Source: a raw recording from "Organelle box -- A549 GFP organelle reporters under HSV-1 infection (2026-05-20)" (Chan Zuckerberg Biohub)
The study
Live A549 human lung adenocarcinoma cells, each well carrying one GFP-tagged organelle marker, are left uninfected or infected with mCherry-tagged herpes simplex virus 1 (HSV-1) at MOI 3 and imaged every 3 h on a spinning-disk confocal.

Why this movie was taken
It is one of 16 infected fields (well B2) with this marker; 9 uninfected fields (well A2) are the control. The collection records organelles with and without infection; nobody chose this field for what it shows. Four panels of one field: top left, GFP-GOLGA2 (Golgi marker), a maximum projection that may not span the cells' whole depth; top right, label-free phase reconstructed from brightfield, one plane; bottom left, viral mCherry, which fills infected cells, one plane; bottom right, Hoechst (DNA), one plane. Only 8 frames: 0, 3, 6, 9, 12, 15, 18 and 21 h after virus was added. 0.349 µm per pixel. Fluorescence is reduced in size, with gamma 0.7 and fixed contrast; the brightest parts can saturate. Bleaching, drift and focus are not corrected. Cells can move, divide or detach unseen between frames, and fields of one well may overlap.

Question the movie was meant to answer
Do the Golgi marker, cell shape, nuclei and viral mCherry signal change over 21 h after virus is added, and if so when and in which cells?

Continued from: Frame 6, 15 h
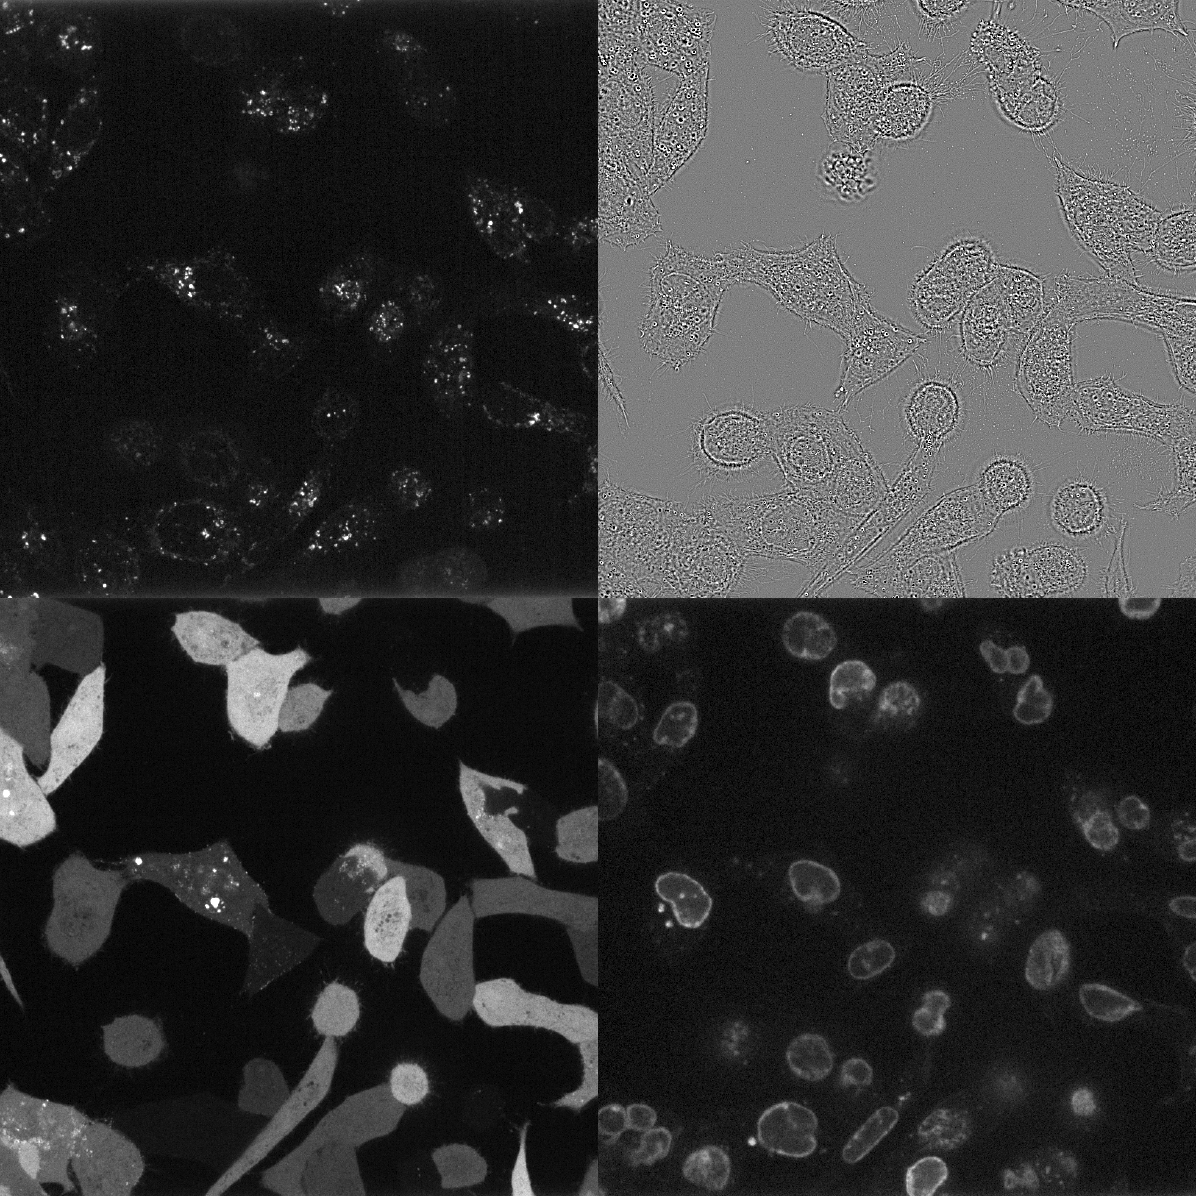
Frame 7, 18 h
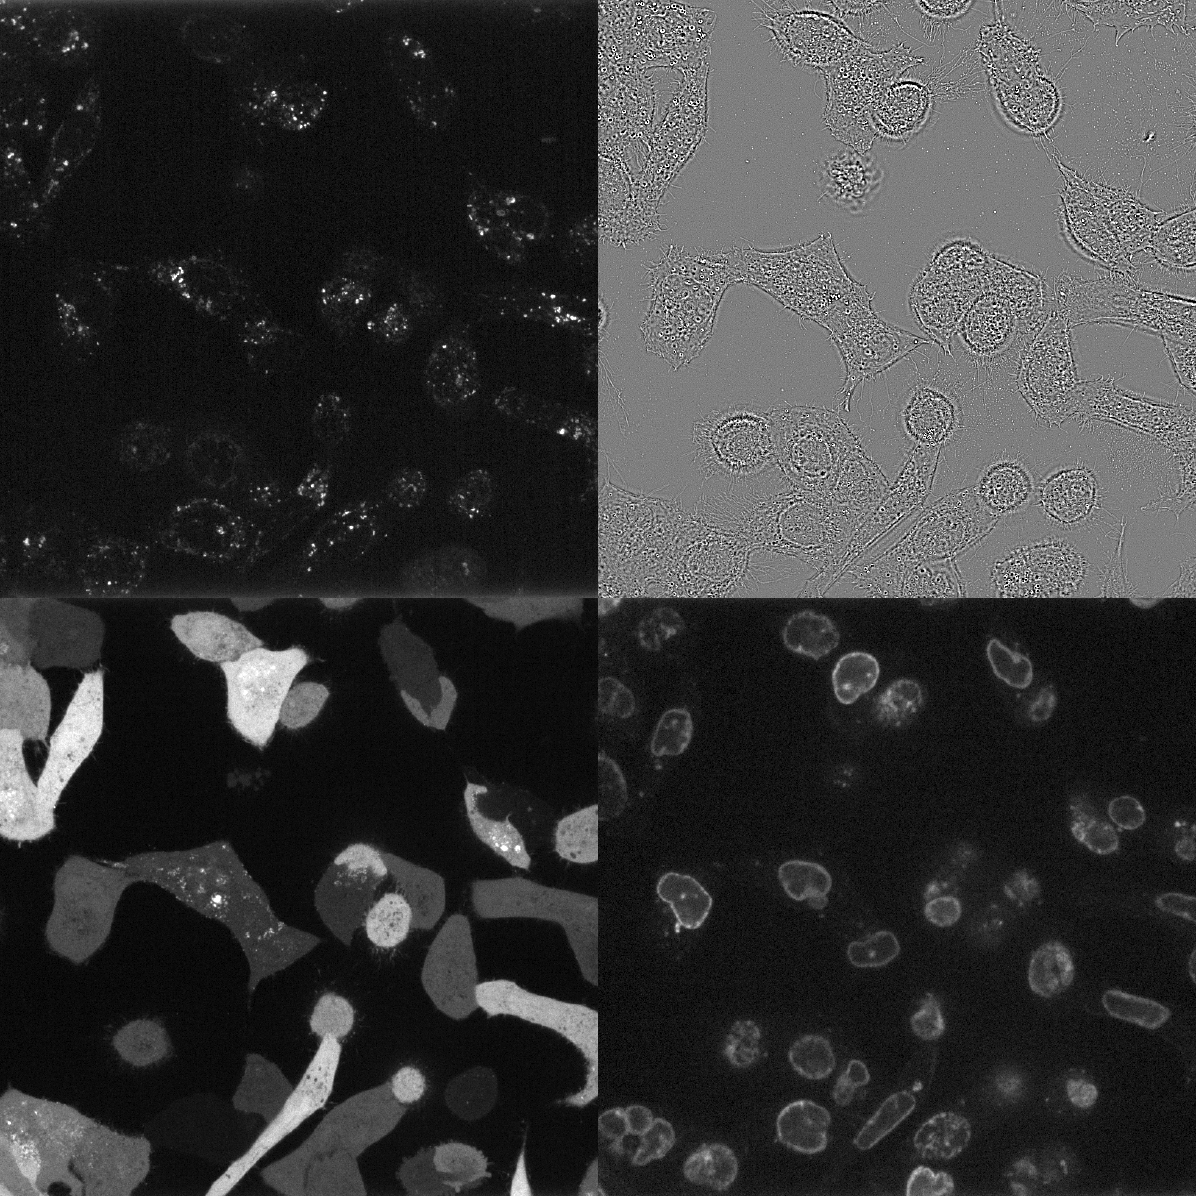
Viral expression is now claiming some of the last holdouts. The upper-right neighbour that was dark at 15 h now fills with mCherry, and its nucleus has a smooth Hoechst rim around a dark interior. A rounded lower-right cell glows faintly. Late primary infection or spread from a neighbour would both fit. The long-dying cell's fragments also glow weakly.

The pointed cell and the triangular cell beside it may have fused. At 15 h a sharp mCherry step of about threefold separated them. Now the triangular cell has risen to the pointed cell's level, which has barely changed, and no clear border can be traced in phase; puncta line up at the junction and both nuclei are still present. HSV-1 glycoproteins can drive fusion, but the triangular cell may simply have caught up in expression behind an unresolved border, which the line of puncta could mark.

Many of the pointed cell's large mCherry accumulations have given way to smaller puncta, perhaps through transport or fragmentation, though one plane could miss some; the largest persists. Its GOLGA2 cluster looks looser, so this long-standing exception is weakening. Elsewhere the Golgi stays scattered, with no sign of reassembly.

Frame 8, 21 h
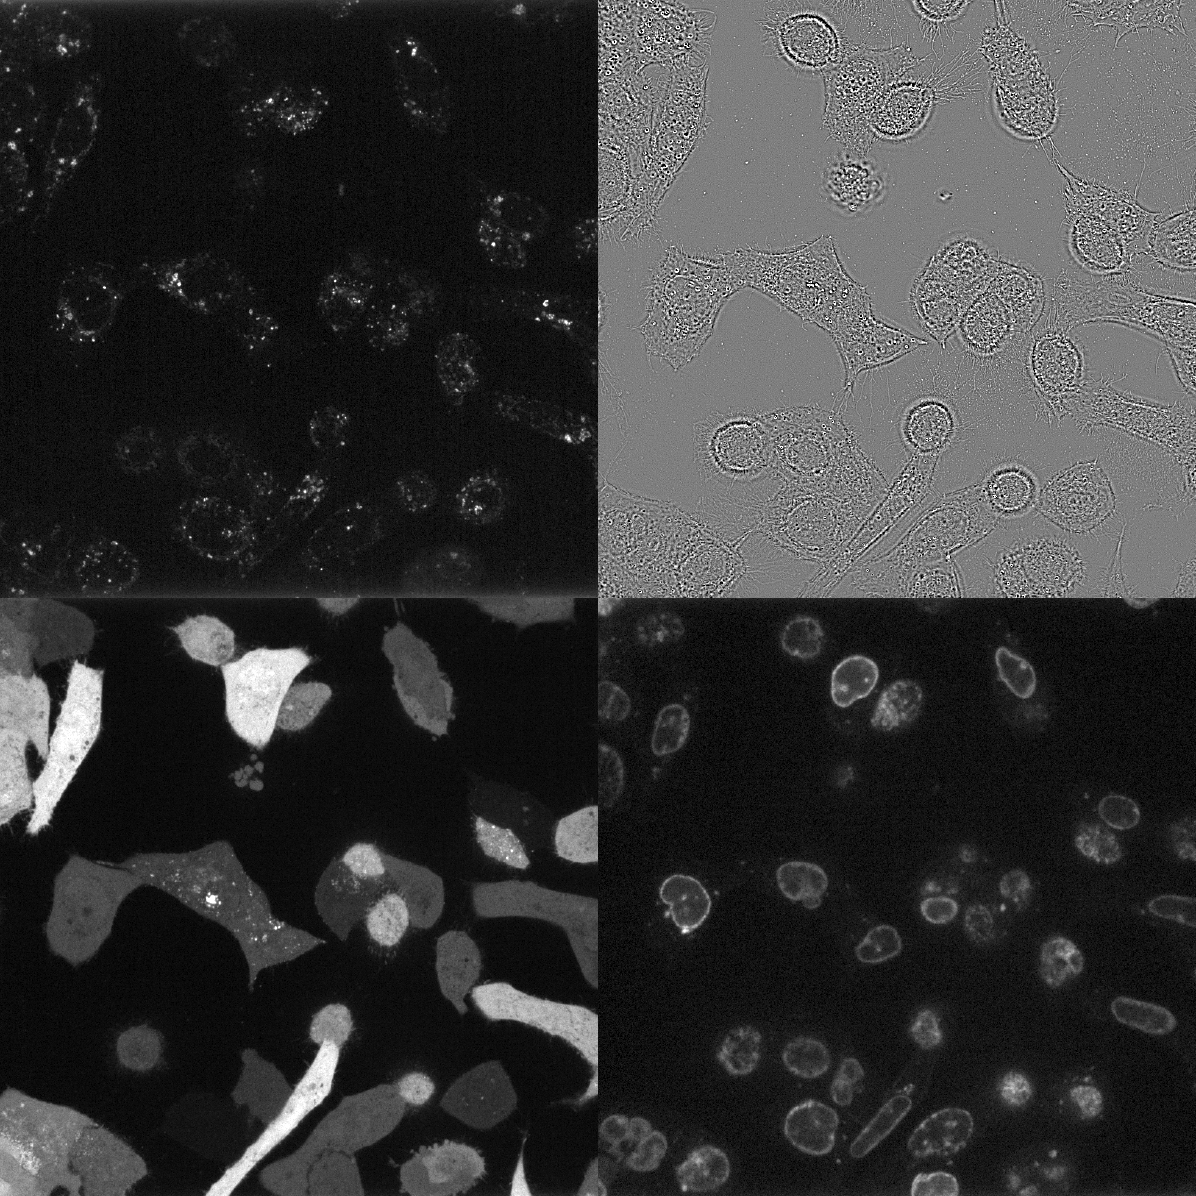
Infected cells are still producing reporter and contracting, with no sign of organelle recovery. The upper-right cell that lit up at 18 h has nearly caught up with its neighbour. The border between them is still visible, so rising expression rather than fusion explains the match. By contrast, the pointed and triangular cells still show no mCherry step, which keeps fusion plausible, but the triangular end is now somewhat brighter, so separate expression is not excluded; their nuclei remain separate.

Shape change still runs both ways. The uppermost cell of the upper trio, one right of centre and the right-hand cell with mCherry puncta have rounded up, the second with clumpier Hoechst. The faint lower-right round cell has respread while its mCherry rose, so reporter expression does not commit a cell to rounding.

GOLGA2 remains dispersed; in the cell left of the pointed one, it has gone from a one-sided patch to puncta around the nucleus. The dying cell's fragments are brighter in mCherry, possibly from infection, uptake or autofluorescence. Over 21 h, Golgi scattering broadly accompanied infection but its timing varied. In uninfected fields GOLGA2 stays in compact clusters to 21 h, so culture and imaging alone do not explain the scattering.

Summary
HSV-1 expresses its genes and replicates in the nucleus, then depends on host membranes for envelopment, so nucleus, Golgi and cell shape can all change in one infected cell. At 0 h, A549 cells were spread, without visible mCherry, and mostly had one compact juxtanuclear GOLGA2 cluster. By 3 h several had rounded or retracted, and two of the rounded ones showed faint mCherry. By 6 h about sixteen expressed it unequally, islands were separating, and some nuclei had Hoechst rims around dark interiors, probably replication compartments displacing chromatin. Two cells had clearly lost their GOLGA2 cluster. Most cells were positive by 9 h, and Golgi scattering was common by 12 h. From 15 to 21 h, late cells gained reporter and nuclear rims persisted. Some cells rounded while others respread. The pointed cell kept a GOLGA2 cluster long after its nucleus changed. No clear Golgi reassembly was seen, and most cells remained attached.

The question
Largely answered. All four readouts change, but not in a fixed order. Rounding and the first faint mCherry appear together at 3 h, in only some of the same cells; widespread mCherry and nuclear rims follow at 6 h; Golgi scattering begins in two cells at 6 h and is widespread by 12–15 h. The share of bright GOLGA2 area in large pieces falls from 91% at 0 h to 64% at 9 h, 25% at 12 h and 19% at 21 h. Two other infected fields fall to 20–29%, while three uninfected fields stay near 95%. Uninfected islands also stay flat, close their gaps and nearly double their nuclei, with few nuclear rims and no mCherry; this field shows no clear mitosis and no rise in nuclei. Ordinary culture and imaging therefore do not cause these changes, although this does not show how the virus does, and the wells may differ in handling. Other work in fibroblasts also found Golgi fragmentation late in HSV-1 infection, with loss of the microtubule-organizing centre [PMC7948757]. The 0, 6, 12 and 21 h frames show the changes best. One spread cell stays at background mCherry to 21 h, and its GOLGA2 was only ever a faint rim. Three-hour gaps blur the order, single planes miss rounded cells, and some GOLGA2 dimming may be bleaching.

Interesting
1. A spread lower-left cell has only weak mCherry, detectable from 9 h and level after 12 h, yet its chromatin is already rimmed at 9 h and by 15–21 h its once-clustered GOLGA2 surrounds the nucleus as puncta. Since uninfected cells do not change this way, infection with low reporter expression is the likelier reading. The mismatch is fairly certain; its cause is not. Stain ICP4 and ICP8.

2. The pointed and triangular cells have a threefold mCherry step at 15 h but none at 18–21 h, with separate nuclei. Glycoprotein-driven fusion would explain this, but so would matched expression, and the triangular end is brighter at 21 h; confidence is low to moderate. Test with a membrane dye and photobleaching across the junction, or with gB-null virus.

3. In the central group, two bright rounded cells end up surrounded by dimmer, spread neighbours without visible mixing of reporter. They could lie on top, or be partly engulfed, which might shelter virus or aid spread. The arrangement is clear, engulfment is a guess. Three-dimensional imaging with a membrane marker would distinguish them.

